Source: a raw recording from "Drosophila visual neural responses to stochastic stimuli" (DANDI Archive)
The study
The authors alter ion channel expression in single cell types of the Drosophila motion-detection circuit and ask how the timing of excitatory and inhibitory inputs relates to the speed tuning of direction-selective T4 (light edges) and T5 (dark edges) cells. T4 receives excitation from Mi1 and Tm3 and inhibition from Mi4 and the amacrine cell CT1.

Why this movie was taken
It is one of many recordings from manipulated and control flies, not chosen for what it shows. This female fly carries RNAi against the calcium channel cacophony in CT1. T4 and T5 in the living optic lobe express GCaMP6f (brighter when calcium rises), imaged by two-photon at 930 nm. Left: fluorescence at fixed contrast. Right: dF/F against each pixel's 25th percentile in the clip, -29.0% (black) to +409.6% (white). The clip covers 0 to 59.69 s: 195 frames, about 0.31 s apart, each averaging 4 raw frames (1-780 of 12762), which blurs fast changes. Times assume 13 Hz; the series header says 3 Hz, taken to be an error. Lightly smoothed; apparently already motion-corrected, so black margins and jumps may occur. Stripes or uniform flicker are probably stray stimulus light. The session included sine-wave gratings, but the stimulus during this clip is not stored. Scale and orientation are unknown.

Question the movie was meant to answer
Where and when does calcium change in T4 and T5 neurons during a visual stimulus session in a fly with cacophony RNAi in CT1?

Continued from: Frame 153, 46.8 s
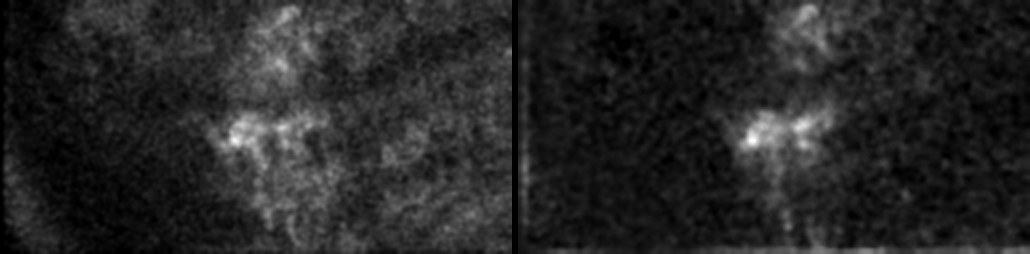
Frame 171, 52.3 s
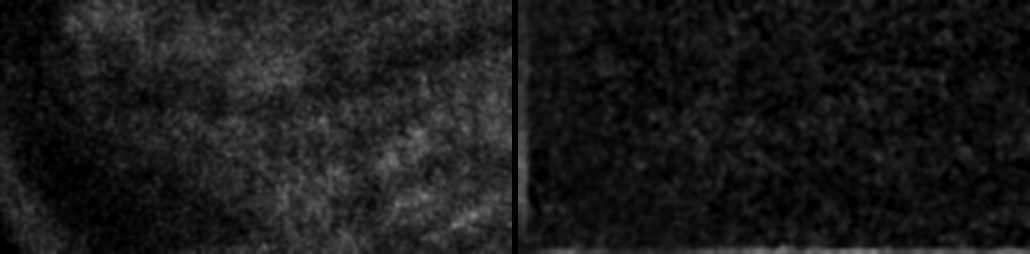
The T4/T5 cells carry the fourth sweep to its end, then return to rest. At 47.1 s calcium peaks in a compact branched group that was already part of the broad activation, and at 47.4 s it passes to processes slightly farther from the banded neuropil while the diffuse-neuropil patch goes quiet. By 47.7 s the central sites have lost most of their dF/F, and calcium is instead raised in a ring of spotted processes farther along, with a faint trail back toward the central group. This is the third sweep's direction, at a slightly faster pace, and each step lasts only a frame or two, so a moving edge probably recruits neighbouring columns in turn. The ring is still active at 48.0 s and silent by 48.6 s, probably because the edge left its receptive fields.

A weak second activation follows from 49.2 s, in a compact group near the earlier central site and a spot in the banded neuropil. Raw neuropil also brightens there, so a slight focal shift could contribute, but a control fly shows a similar weak rise at this time, which favours the stimulus. The signals fade over the next two seconds, and cells are near baseline at 52.3 s. The sweep was broad but brief, which gives no support for prolonged firing under CT1 knockdown.

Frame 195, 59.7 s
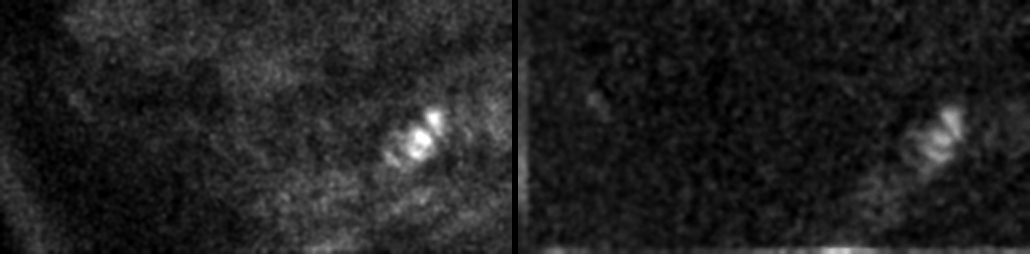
T4/T5 cells stay at rest until about 57 s, then repeat the opening of the first bout. The corner tissue brightens from 57.2 s, a weak branched group in the strip follows at 57.8 s, and a compact group in the banded neuropil switches on at 58.5 s, peaks near 59.1 s and is still active when the clip ends at 59.7 s. Its bright lobes are the same terminals that rose at 9.5 s and peaked at 10.8 s, in nearly the same pattern, again with the corner tissue brightening a little over a second before. They are probably axon terminals in one lobula plate layer, and their return about 49 s later suggests that the same stimulus has been shown again.

At 58.5 s a second site far from this group, near the field's border, is also active; by 59.7 s it is quiet and a small spot on the opposite side has appeared. In the main group, one end fades first while the other stays high, the same order as in the first bout, so this is probably a handoff between neighbouring terminals rather than movement.

Continued or repeated drive is likely; whether weakened CT1 inhibition prolongs it remains untested.

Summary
T4 (light edges) and T5 (dark edges) cells report local motion by comparing excitatory and inhibitory inputs arriving at different times. Known work places CT1 among those inhibitory inputs, and its cacophony knockdown should weaken GABA release.

The population was mostly at rest, with brief, local calcium rises. An initially active cluster fell silent within about 0.6 s. Banded neuropil, probably lobula plate, activated from 9.5 s. Four ordered sweeps then crossed the rest of the field: 11.1–13.5 and 23.4–25.8 s toward the banded neuropil, 33.8–35.7 and 45.8–48.0 s away from it. Within each sweep, active sites in the strip and in the diffuse neuropil stayed nearly level. A forked group stayed active for about 2 s (15.7–17.8 s), a small edge site for nearly 5 s (26.8–31.4 s), and banded terminals outlasted the third sweep, fading by 38.5 s. The banded terminals of the first bout fired again at 58.5–59.7 s.

A straight edge moving across retinotopic columns, then reversing, probably explains the sweeps. Four other flies, two of them genetic controls, show sweeps at matching times. Tissue movement was slight and explains little of this, though it may have affected sites at the field's margin.

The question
Largely, for where and when. Calcium rose along the strip opposite the banded neuropil (12.3 and 34.8 s), in the diffuse neuropil (12.3 s) and in banded neuropil (10.8, 36.0 and 59.1 s), separated by quiet periods (22.5 s). dF/F separates these responses from resting brightness but hides any steady rise in baseline.

The stimulus is not stored, so edges are inferred. The movie does not separate T4 from T5 or identify layers securely. The sweeps last about as long at each site (median about 0.6 s) here as in the unmanipulated Mi1 control (0.6–0.9 s), but with few flies, unmatched planes and 0.31 s averaging this cannot show what CT1 knockdown changed in timing, speed tuning or direction selectivity; the CT1-driver control was too noisy to compare. Knockdown strength is unknown.

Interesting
1. Sweeps come in pairs, about 12.3 s apart, first in one direction and then in the other (12.3, 24.6, 34.8, 47.1 s). I am fairly sure they are a stimulus-locked retinotopic wave. The fall at each site, by half or more in about 0.3 s, is within reach of GCaMP6f [PMC5138832]. Test with edges of known position and unaveraged frames.

2. Corner tissue beyond a dark gap flared with the first and third sweeps (12.3, 34.8 s) but not the second and fourth, and another knockdown fly responded strongly only to the first and third. Background in dark areas was also higher after those two sweeps, as if the screen had turned brighter. Perhaps light and dark edges alternated and the corner is rich in T4. I am moderately sure. Test with T4- or T5-specific drivers and the stimulus record.

3. Response duration differs between sites: most last a frame or two, but the forked group, the edge site and the banded terminals (35–38.5 s) last longer. A control fly also had activity lasting several seconds (25.5–33 s), so weaker inhibition is not required; repeated drive or differences between dendrites and terminals could explain it. My confidence is low. Test with matched controls, repeated identical stimuli and CT1 calcium imaging to check the knockdown.

